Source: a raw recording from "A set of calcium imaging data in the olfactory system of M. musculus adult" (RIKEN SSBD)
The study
In vivo two-photon GCaMP imaging of sensory neurons, their glomerular axon terminals, and mitral/tufted cells compares activity during nasal airflow (natural breathing, artificial sniffing or continuous flow) and during odors at several dilutions.

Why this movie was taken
One of many recordings; this one is the continuous-airflow condition with benzaldehyde 1:1000, and the record also lists a periodic-airflow counterpart (one artificial sniff per 0.6 s). Imaged: mitral/tufted cells in the olfactory bulb, inferred to be dendrites in glomeruli. Both panels show the same 509 x 24 µm strip, 0.66 µm per pixel. Top: GCaMP fluorescence (gray, fixed contrast). Bottom: dF/F against the 41-46 s mean: black no change, red +30%, yellow +80%, white +150% or more, blue -25%, cyan -50%. 188 frames, 0.106 s apart, each the mean of 3 scans, cover 41.0-60.8 s of a 315 s recording. Odor onset (first of six presentations) is inferred at about 48 s, not recorded; offset is not given, and the odor may be pulsed. Blurred; no motion or bleaching correction; detector offset not subtracted. It may be uneventful.

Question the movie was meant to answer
Does fluorescence along the strip change around the presumed odor presentation under continuous airflow, and if so where, when and in which direction?

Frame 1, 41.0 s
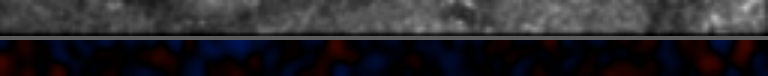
The mitral and tufted cells are at a pre-odor baseline, with no group of dendrites standing out as active. Each of these output neurons normally sends an apical dendrite into one glomerulus, where its tuft receives glutamate from sensory axons that share one odorant receptor. Excitation and spikes let calcium into the tuft, and GCaMP brightens. Periglomerular and granule cells inhibit these neurons, so an odor can also lower calcium where there is ongoing activity to suppress.

The mottled GCaMP signal along the strip is probably dendritic neuropil crossing several glomeruli. The darker gaps may be glomerular borders or vessels, and the brighter stretch at one end could reflect denser labelling or higher resting calcium. Changes from the 41-46 s mean are weak, small patches of both signs intermixed within glomerulus-sized stretches, which fits noise or slight tissue movement better than a shared input to one tuft population.

Benzaldehyde is expected at about 48 s. Sniffing usually delivers odor in pulses, and in other work many sensory neurons also respond to airflow pressure. Steady flow removes that rhythm, so the test is whether odor alone excites or suppresses particular glomeruli, and whether the response lasts or adapts.

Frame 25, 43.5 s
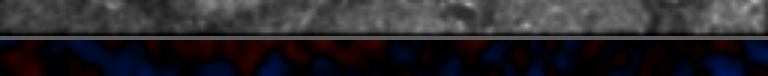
The mitral and tufted cells stay near baseline before the odor, but one patch of neuropil may have fired briefly on its own. From about 41.8 to 42.1 s, a stretch roughly 40 µm long, a little over a third of the way along the strip, rises by about 7% on average and by almost 20% at its brightest spot, and a thin oblique process within it, probably a dendrite, brightens too. By 42.2 s the rise is gone. It ends near a step in resting brightness that could be a glomerular edge.

A spontaneous burst shared by dendrites of one tuft would fit, since GCaMP signals from short bursts fade within a fraction of a second. A small focus shift could also sharpen the process, and one occurrence cannot settle it.

The weak dip along much of the strip at 42.3 s does not last, so it is poor evidence for inhibition. By 43.5 s only mixed, weak fluctuations remain. That does not mean the cells are silent: in rats under continuous nasal airflow, mitral cells fired continuously without a breathing rhythm (PMC3027679), and tonic firing would be hidden here because the reference mean was taken under the same airflow.

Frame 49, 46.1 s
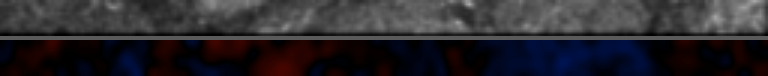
Before the odor, the mitral and tufted tufts fluctuate in glomerulus-sized groups rather than brightening steadily. At 43.9-44.2 s the neuropil at the bright end of the strip rises together by roughly 6-12%, stopping at the dark gap beside it, and the rise is gone by 44.4 s. The roughly 100 µm stretch on the other side of that gap lifts by about 5% around 45.1-45.3 s and lies about 4% below its mean by 46.1 s. Near the dimmer end, a small stretch of neuropil beyond its first border rises by about 9% at 45.4 s. The patch with the oblique process brightens weakly again at 46.1 s, by about 4%.

Opposite halves of each stretch rise and fall together, while the dark gap stays flat and signals across resting borders are much less related. Each stretch may therefore be one glomerulus whose dendrites share excitation and local inhibition. The dip could be inhibition or simply calcium falling after activity. Sideways tissue movement is too small to explain fluctuations this coherent, but small focus shifts remain possible. An odor response would need to be larger or longer-lasting.

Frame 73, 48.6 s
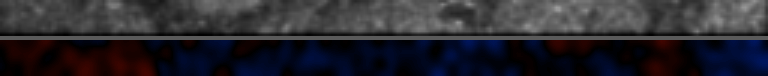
The mitral and tufted tufts are still fluctuating in separate glomerulus-sized groups, and no clear benzaldehyde response has appeared by the presumed onset. The roughly 100 µm stretch that was below its mean at 46.1 s rises to about +6% by 46.5 s, filling the region between its resting borders, and is slightly low again by 46.9 s. So fast a reversal argues against lasting inhibition; a brief shared burst is more likely, and it strengthens the case that this stretch is one glomerulus. The dimmer end has its own brief rise of about 8% at 46.8 s.

The largest spontaneous event so far comes from the bright end: its neuropil rises together to about +13% at 48.0-48.1 s, is back near its mean by 48.3 s, and falls about 9% below it at 48.5 s. The timing is close to presumed odor arrival, but this region burst almost as strongly at 43.9 s, so spontaneous activity is enough to explain it, and the dip may be brief inhibition after it. At 48.6 s the opposite end is only about 3% up, no more than its usual flicker. The mid-strip neuropil dips about 6% at 48.5 s and is already recovering, too brief to show lateral inhibition.

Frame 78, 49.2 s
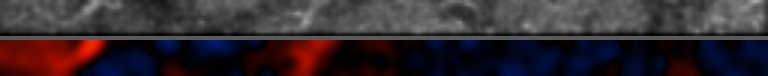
Mitral and tufted dendrites at two separate sites become active almost at once, the best candidate yet for a benzaldehyde response. At 49.2 s, within one 0.1 s frame, about 70 µm of neuropil at the dimmer end rises together by roughly 15%, about twice its largest earlier fluctuation, and the oblique process bounding it reaches about +35%. The familiar oblique process a little over a third of the way along brightens by up to about 20% too, with its surrounding patch up about 10%, while the tissue between stays near or below its mean.

So sudden a rise fits a burst of spikes letting calcium into the dendrites. Simultaneous activity well over 100 µm apart suggests shared drive, possibly odor, though coincident spontaneous bursts remain possible. Tissue movement could sharpen thin processes but explains the broad rise less well.

The roughly 100 µm stretch beside the dark gap rose from 48.7 s to about +8% at 49.0 s, its largest swing so far, then fell to slightly below its mean, too briefly for a sustained response.

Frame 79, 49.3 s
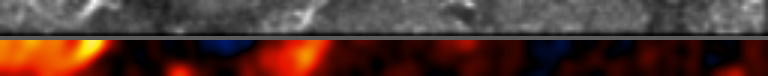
Two groups of mitral and tufted dendrites are now strongly excited, most likely by benzaldehyde. Within 0.1 s, the neuropil at the dimmer end triples its rise, from about +15% to +45-50%, and its bounding oblique process passes +100%. The site a little over a third of the way along averages about +30% and exceeds +50% at its brightest, and the active area widens to roughly 40 µm, filling the same patch that flickered at 41.8 s and stopping sharply at the resting-brightness step.

This exceeds every earlier fluctuation and grows in place at both sites, so calcium entry from a shared burst of synaptic drive and spikes now explains it better than focus shift. GCaMP's own lag probably adds to the climb.

Most tissue between the sites stays near its mean, so the excitation is selective, as expected if the two patches belong to different responsive glomeruli. In particular, the neuropil just beyond the bounding process stays near its mean, so that process probably marks a glomerular edge. The rest of the strip rises only faintly, and the scattered dips shrink, giving no sign of lateral inhibition yet.

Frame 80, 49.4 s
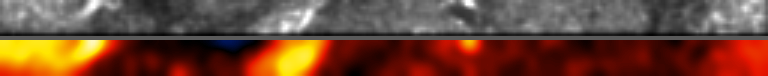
Benzaldehyde is now probably recruiting a third group of mitral and tufted dendrites, about 0.2 s after the first two. Roughly 40 µm of neuropil at the bright end jumps from about +6% to almost +30% in one frame, more than twice its largest spontaneous swing of about 13%. A later start could mean that its receptor is less sensitive to benzaldehyde, so its sensory axons reach an effective firing rate only as odor builds up. Slower local circuitry is another possibility.

The first two groups keep loading calcium: the neuropil at the dimmer end reaches about +70-80%, the patch a little over a third of the way along averages about +60% with its core above +80%, and the bounding process exceeds +100%. The patch has widened to roughly 50 µm, while the dimmer end still stops at its bounding process.

A small spot beside a dark gap mid-strip jumps to more than +50%, perhaps one process, though slight movement at that edge could contribute. The mid-strip neuropil rises by only about 10-15%, possibly from weak excitation or out-of-focus fluorescence, and inhibition is still not evident.

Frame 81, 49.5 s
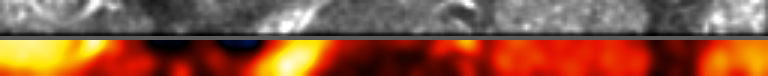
Two more groups of mitral and tufted dendrites are recruited about 0.3 s after the first two sites. The roughly 100 µm stretch that earlier swung as a unit jumps from about +10% to about +33% within one frame. The rise is nearly uniform and stops at both resting borders, which strengthens the case that this is one glomerulus whose tuft dendrites share excitation. The dark gap beside it holds near +10%, so spillover from neighbours or a strip-wide artifact is unlikely. At the same moment, about 30 µm of neuropil just beyond the process bounding the dimmer end rises from +10% to +25%. It stayed quiet while its neighbour fired, so it is probably a separate tuft.

The bright end climbs to about +53%, confirming that its recruitment was not a single-frame flicker. The patch a little over a third of the way along averages +80%, with its core above +120%. The dimmer end is still climbing and reaches about +87%. Staggered onsets fit tufts with different benzaldehyde sensitivity or local-circuit delays.

Tissue midway along the strip is only about 10% up, weak enough to be slight excitation or out-of-focus light. A small dip beside the strongest patch could be inhibition or movement.

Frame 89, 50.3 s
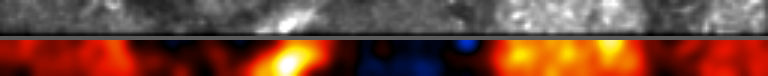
The mitral and tufted groups now wax and wane with separate time courses, which argues against steady odor drive shared equally. The dimmer end falls from its 49.5 s peak of about +87% to +15% by 49.9 s, then fires again to about +50% at 50.1 s and sinks once more, two bursts about 0.6 s apart. Its bounding process fires ahead of the second burst, back above +100% at 49.9 s, so it may belong to a different cell. The patch a little over a third of the way along averages about +85%, sags slightly, and peaks again with the dimmer end at 50.1 s.

The roughly 100 µm glomerulus-like stretch keeps different time: it peaks near +95% at 49.7 s, sags to about +30% at 50.1 s just as the dimmer end fires, then climbs again. The tuft beyond the bounding process also peaks at 49.7 s, at about +40%, and recovers only slightly by 50.3 s. These interleaved bursts fit local-circuit interactions or pulsed drive better than tissue movement.

The mid-strip neuropil has lost its early rise and is only about 2-3% below its mean at 50.3 s, too little to show lateral inhibition. The small spot beside the dark gap has faded from above +50% to about -15%.

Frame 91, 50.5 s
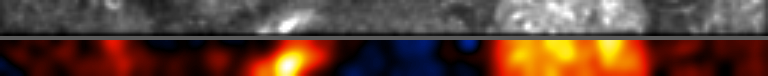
The mitral and tufted groups are splitting: the tufts at both ends lose their calcium while two others stay excited. The dimmer end drops from about +17% at 50.3 s to +4%, and its bounding process fades to about +20%. At the opposite, brighter end, neuropil falls in two steps from about +25% to under +10%. Decay this fast suggests that both groups have nearly stopped firing and GCaMP is simply unloading. The small tuft beyond the bounding process outlasts its neighbour, still at about +15-20%.

The roughly 100 µm glomerulus-like stretch reaches the top of its second rise, about +60%, at 50.4 s, about 0.75 s after its first peak. The core of the patch a little over a third of the way along stays bright, but its flanks shrink and its average falls from about +70% at 50.3 s to +50%, so its drive is weakening too. Benzaldehyde is probably still present. The falling tufts may have sensory input that adapts sooner, or stronger periglomerular inhibition; in other work, glutamate input itself adapts in some glomeruli and builds up in others (PMC8059884).

Mid-strip neuropil is about 4% below its mean, no deeper than its 48.5 s dip.

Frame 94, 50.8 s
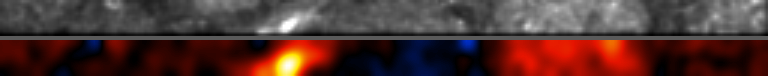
Only one mitral/tufted group now holds strong excitation. The roughly 100 µm glomerulus-like stretch, which I grouped with the sustained responders, is better described as firing in bursts. Its dendrites lose more than half their calcium signal together, falling from about +58% to +25% in 0.3 s, with most of the drop by 50.8 s. This fast, then slower fall fits GCaMP unloading after firing drops sharply. Its two peaks lie about 0.75-0.85 s apart and the dimmer end's two lay about 0.6 s apart, so a slow circuit rhythm, breathing or pulsed odor could be driving them, but two peaks each cannot establish a rhythm.

The patch a little over a third of the way along slips only slightly, from about +50% to +45% on average, with its brightest spot still near the display limit. Its cells probably still receive strong benzaldehyde drive. The process at the dimmer end and the tuft beyond it have faded below +10%.

Mid-strip neuropil stays about 3-4% below its mean as one neighbour falls. Inhibition could outlast that activity or come from the patch, but a dip this small could also be a focus change.

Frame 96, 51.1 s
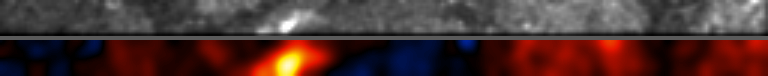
The last strongly excited mitral/tufted group sags but is still active. The patch a little over a third of the way along is down to an average of about +42% at 51.0-51.1 s, half its level at 50.1 s, and its core, which had filled the display range, briefly falls to about +100% and is already edging up at 51.1 s. Its dendrites are probably still firing, but less, as sensory input fluctuates, odor thins or periglomerular inhibition builds.

The roughly 100 µm glomerulus-like stretch pauses near +25%, then drops together to about +16% at 51.1 s, so its dendrites keep unloading calcium with no third large burst. In that same frame, neuropil at the bright end rises from about +7% to +15%. Opposite changes across the dark gap argue against a strip-wide artifact and suggest separate glomerular drive, but this rise is still about the size of the bright end's pre-odor bursts and needs to persist.

The dimmer end is back near its mean, while the small tuft beyond its bounding process stays near +10%. The shallow mid-strip dip of a few percent continues unevenly, leaving inhibition unproven.

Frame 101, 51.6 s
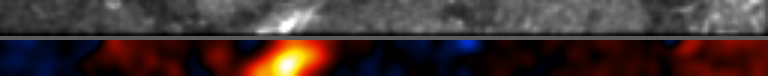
The mitral and tufted group a little over a third of the way along has regained its drive: its average climbs from about +42% to +60% by 51.5 s, the core is back near the display limit, and strong signal spreads again along the oblique process, so the sag at 51.0 s was temporary. Its dendrites probably still receive strong benzaldehyde input; a rise filling the whole patch is hard to explain by slight movement of one process.

The bright end reactivates with it, rising to about +20% at 51.4 s, above any of its pre-odor bursts, before easing to +10% by 51.6 s. That favours weak renewed odor drive shared by these two sites. The roughly 100 µm glomerulus-like stretch shows only a faint shoulder of about +12% at 51.4 s, then falls almost to baseline together at 51.6 s. A third full-sized burst is therefore missing there.

The dimmer end settles about 4% below its mean, which could be inhibition after its burst or focus drift. The mid-strip dip has nearly gone while the patch stays active, which weakens the case for steady lateral inhibition from it.

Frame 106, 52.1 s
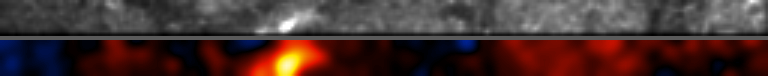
The roughly 100 µm glomerulus-like stretch is becoming active again after nearly returning to baseline. Its mitral and tufted dendrites stay near their mean until 51.8 s, then rise together to about +13% by 52.1 s, still within the same resting borders. The rise already exceeds this stretch's largest pre-odor swing, about +8%, so it is more likely to carry some remaining benzaldehyde drive, or release from inhibition, than to be ordinary spontaneous activity. It is far slower and smaller than the jump at 49.5 s, so a modest increase in firing fits better than another strong synchronized burst.

Across the dark gap, the bright end wavers between about +6% and +11%, with no clear opposite change to suggest mutual inhibition.

The patch a little over a third of the way along holds about +56% until 51.9 s, then falls to about +43% as its flanks narrow. Its cells probably remain driven, though less strongly.

The dimmer end briefly returns to its mean at 51.7 s before dipping about 5% again, so any suppression there is not steady.

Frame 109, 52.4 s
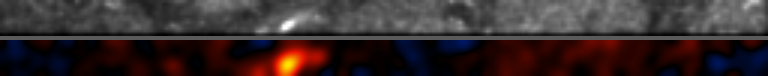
The last strongly driven mitral and tufted group is now losing calcium, although its dendrites are probably still firing. The patch a little over a third of the way along falls from about +43% to +21% on average in 0.3 s, and its core from about +115% to +65%, below its temporary dip at 51.0 s, while its flanks shrink toward the oblique process. The dimmer end lost its signal faster after 49.5 s, so this gradual fall looks more like reduced firing than a sudden stop with GCaMP simply unloading. Adapting sensory input, thinning benzaldehyde or growing periglomerular inhibition could each reduce the drive. This patch has recovered before, so the decline may not be final.

The roughly 100 µm glomerulus-like stretch peaks at about +16% at 52.2 s, twice its largest pre-odor swing, then drops together to about +6%. Its renewed activity was brief but stronger than its spontaneous fluctuations. Across the dark gap, the bright end also weakens to its mean or slightly below. That shared fall gives no support to mutual inhibition between them.

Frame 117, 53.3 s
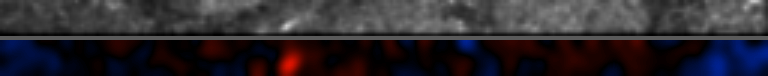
The most persistent benzaldehyde response is winding down, while the tufts at the two ends, which stopped firing first, fall slightly below their pre-odor level. The core of the patch a little over a third of the way along holds until 52.7 s, then declines smoothly, its brightest spot from about +85% to +30% by 53.2 s. Its flanks return almost to baseline, leaving mainly the oblique process elevated. Its dendrites are probably firing much less, or have stopped and are clearing calcium slowly. Odor removal or adaptation would fit either.

The dimmer end stays about 4-7% below its mean from 52.9 s, and the bright end sinks from its mean at 53.0 s to about -9% by 53.3 s. Periglomerular inhibition or reduced sensory input after the burst could suppress ongoing activity there. Because both regions lie at the ends of the strip and the dips are no deeper than pre-odor ones, tissue tilt, focus drift or ordinary fluctuation remain real alternatives.

The roughly 100 µm glomerulus-like stretch swings together to about +11% at 53.0 s and then fades, about 0.75 s after its 52.2 s peak and somewhat above its pre-odor range.

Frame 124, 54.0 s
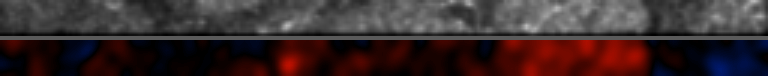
The roughly 100 µm glomerulus-like stretch is becoming active again. Its mitral and tufted dendrites are at baseline at 53.4 s, rise together to about +7% by 53.7 s, pause, then step to about +14% at 54.0 s. The rise fills the stretch up to both resting borders and the adjoining dark gap stays flat, so shared tuft excitation fits better than a strip-wide artifact. It is larger than any pre-odor swing of about +8%, and it follows rises at 52.2 and 53.0 s, so these dendrites appear to be in a more excitable, loosely repeating state. Rebound from inhibition, lingering odor drive or a local-circuit rhythm are all possible.

The patch a little over a third of the way along keeps losing calcium, its brightest spot falling to about +12% by 53.5-53.8 s, as expected if firing had largely stopped. It then recovers to about +25% at 54.0 s, perhaps a small burst, though slight movement of the thin process could contribute.

The dimmer end fluctuates back to its mean or just above, arguing against fixed suppression there. The bright end remains about 5-8% low, so inhibition or focus drift remains open. Mid-strip neuropil rises about 4-5%.

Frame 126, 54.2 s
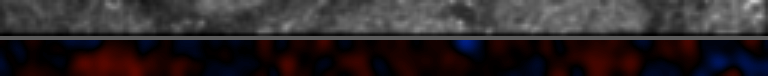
The roughly 100 µm glomerulus-like stretch has ended its small burst. Its mitral and tufted dendrites drop from about +14% to +9% and then to a patchy +3% within 0.2 s, with parts back at their mean. Firing probably fell sharply and GCaMP is unloading, although periglomerular inhibition could have cut the burst short. The burst faded as quickly as a spontaneous swing but was larger, so weak lingering drive or raised excitability cannot be dismissed.

The brightest spot of the patch a little over a third of the way along slips from about +25% to +10%, so its apparent recovery was no renewed response; its odor-driven calcium has almost cleared.

The small tuft beyond the process bounding the dimmer end averages about +5% at 54.2 s, reaching +10% in places, within its usual flicker. The bright end moves back to its mean at 54.1 s and is only slightly low at 54.2 s, which weakens the case for fixed suppression or a lasting focus shift there.

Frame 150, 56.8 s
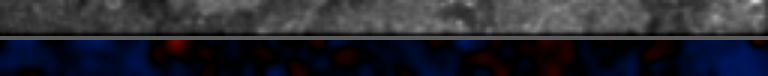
The strong benzaldehyde response is over, and only weak, glomerulus-sized activity remains. The roughly 100 µm glomerulus-like stretch dips just below its mean at 54.4-54.5 s, then its mitral and tufted dendrites stay about 5% up from 54.7 to 55.5 s, and they are mixed around their mean by 56.8 s. The level is within the spontaneous range but is held for longer than most pre-odor swings, so a modest period of raised firing is possible.

The mid-strip neuropil shows a similar weak, lasting rise of about 3% until about 55.3 s before settling. It is small, but steadier than this region was before the odor, so rebound from a slight earlier suppression or a small focus change could each explain it.

The patch a little over a third of the way along has cleared its odor-driven calcium, ending near or slightly below its mean without a second burst.

The bright end stays about 4-7% low for most of the interval, touching its mean near 55.3-55.5 s. Its active neighbour argues against uniform bleaching. The dimmer end also falls about 5% below its mean by 56.5-56.7 s. Inhibition after the response could produce both dips, but tissue tilt or focus drift could too.

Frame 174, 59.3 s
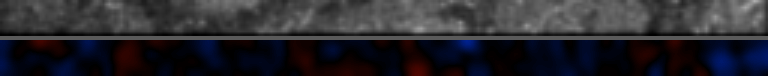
The mitral and tufted cells have returned to weak, glomerulus-sized fluctuations, with no second benzaldehyde response. The roughly 100 µm glomerulus-like stretch swings as a unit: its dendrites dip about 5% below their mean at 57.6 s, recover by 58.0 s, rise by about 4-7% from 58.3 to 58.9 s, and are back near their mean at 59.3 s. Both phases stay largely within the resting borders, so shared changes in firing fit well, and their size now matches the pre-odor activity. The dip alone is too brief and weak to show inhibition.

The bright end varies: it returns to its mean at 57.2-57.4 s, falls to about -8% at 58.1-58.2 s, touches its mean again at 58.5 s and is about 5% low afterwards. The dimmer end also varies, reaching about +5% at 58.3 s and -4% by 58.5 s. Fixed bleaching or focus loss explains these reversals poorly, but fluctuating inhibition and small movements both remain possible.

The patch a little over a third of the way along stays near its mean, so its odor response has not resumed.

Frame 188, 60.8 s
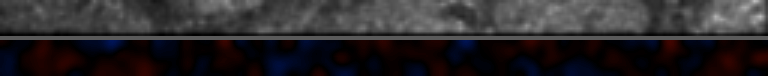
The mitral and tufted cells end the recording near their pre-odor state, with no second benzaldehyde response. At the bright end, the tuft dips about 9% below its mean at 59.5 s, recovers to it by 59.7-60.0 s, dips about 8% again at 60.2 s, and is about 2% above it at the end. Its low level after the odor was therefore intermittent and reversible, which rules out bleaching as the main cause; fluctuating inhibition, ordinary changes in firing and a moving focal plane all fit.

The roughly 100 µm glomerulus-like stretch goes from about -3% at 59.9 s to +4-5% at 60.0-60.3 s and wavers a few percent above its mean until the end, as it did before odor. Around 60.3 s the neuropil across its mid-strip border is also about 3% up, too weak to show shared input.

Overall, under steady airflow, five dendritic regions rose strongly from about 49.2 s, in sequence and each with its own time course. Excitation is clear and probably odor-driven, but inhibition remains unproven, and one presentation cannot confirm the odor link.

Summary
Mitral and tufted cells receive glutamate from sensory axons in glomerular tufts; excitation and spikes admit calcium, which brightens GCaMP, while local interneurons can inhibit them. Under steady airflow, the dendrites showed weak, glomerulus-sized fluctuations before odor (up to about 13%). From 49.2 s, five regions rose strongly, most likely driven by benzaldehyde. The dimmer end and the patch a little over a third of the way along rose first, the bright end joined at 49.4 s, and the roughly 100 µm glomerulus-like stretch and a small tuft beside the dimmer end at 49.5 s. Their time courses then separated. The dimmer end burst twice (about +87% at 49.5 s and +50% at 50.1 s) and was near baseline by 50.5 s, when the bright end was under +10%. The 100 µm stretch peaked at 49.7 s (about +95%) and 50.4 s (+60%), then faded by 51.6 s. The patch averaged +85%, with a core at the display limit, sagged to half by 51.0 s, recovered to +60% at 51.5 s and cleared by about 54 s. The 100 µm stretch made smaller rises of 11-16% until 54.0 s before spontaneous-sized activity returned.

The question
Yes: fluorescence increases at five places, starting at about 49.2 s, roughly 1.2 s after the inferred odor onset. Excitation dominates, is recruited across 49.2-49.5 s, and lasts about 1.2 s at the dimmer end but about 4 s in the patch. The frames at 49.3, 49.5 and 50.8 s show it best against 41.0 s. Decreases are weak: about 4% mid-strip from 50.2 to 51.3 s, and 5-9% at the ends near 53 s, no deeper than pre-odor dips, so they do not show inhibition. Sideways movement was negligible; small focus changes remain possible. The periodic-airflow recording of the same strip recruits the same places, but the bright end reaches about +140% and pulses with the sniffs until about 55 s. There, the mid-strip neuropil also swings by about 20% either way with each sniff, through the odor; steady airflow abolishes that rhythm. The movie answers where, when and direction clearly for excitation; odor timing is inferred and one presentation is shown. Percentages understate true changes because detector offset was not subtracted.

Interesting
1. Tufts fluctuate as glomerulus-sized units before odor, notably the 100 µm stretch at 45-47 s and the bright end at 43.9 and 48.0 s. This could mean shared spontaneous input or dendritic coupling. Quite sure they are units, since halves of each stretch vary together and the dark gap stays flat. Test with a structural dye, then block glutamate receptors or gap junctions.

2. Early bursts interleave: the dimmer end and patch peak together at 49.5-49.6 and 50.1 s, while the 100 µm stretch peaks at 49.7 and 50.4 s, then rises weakly at 52.2, 53.0 and 54.0 s, although airflow is steady. Pulsed odor, breathing-related signals or slow inhibition could cause it. The early peaks are clear, but a regular rhythm is only suggested. Test by recording breathing and odor concentration, and comparing all six presentations.

3. The dimmer end stops early while the patch stays excited for seconds. Different sensory adaptation or periglomerular inhibition could explain this; elsewhere, glutamate input to tufts already differs in this way between glomeruli (PMC8059884). Quite sure the time courses differ, unsure why. Test by imaging sensory terminals in the same glomeruli and blocking GABA receptors locally.

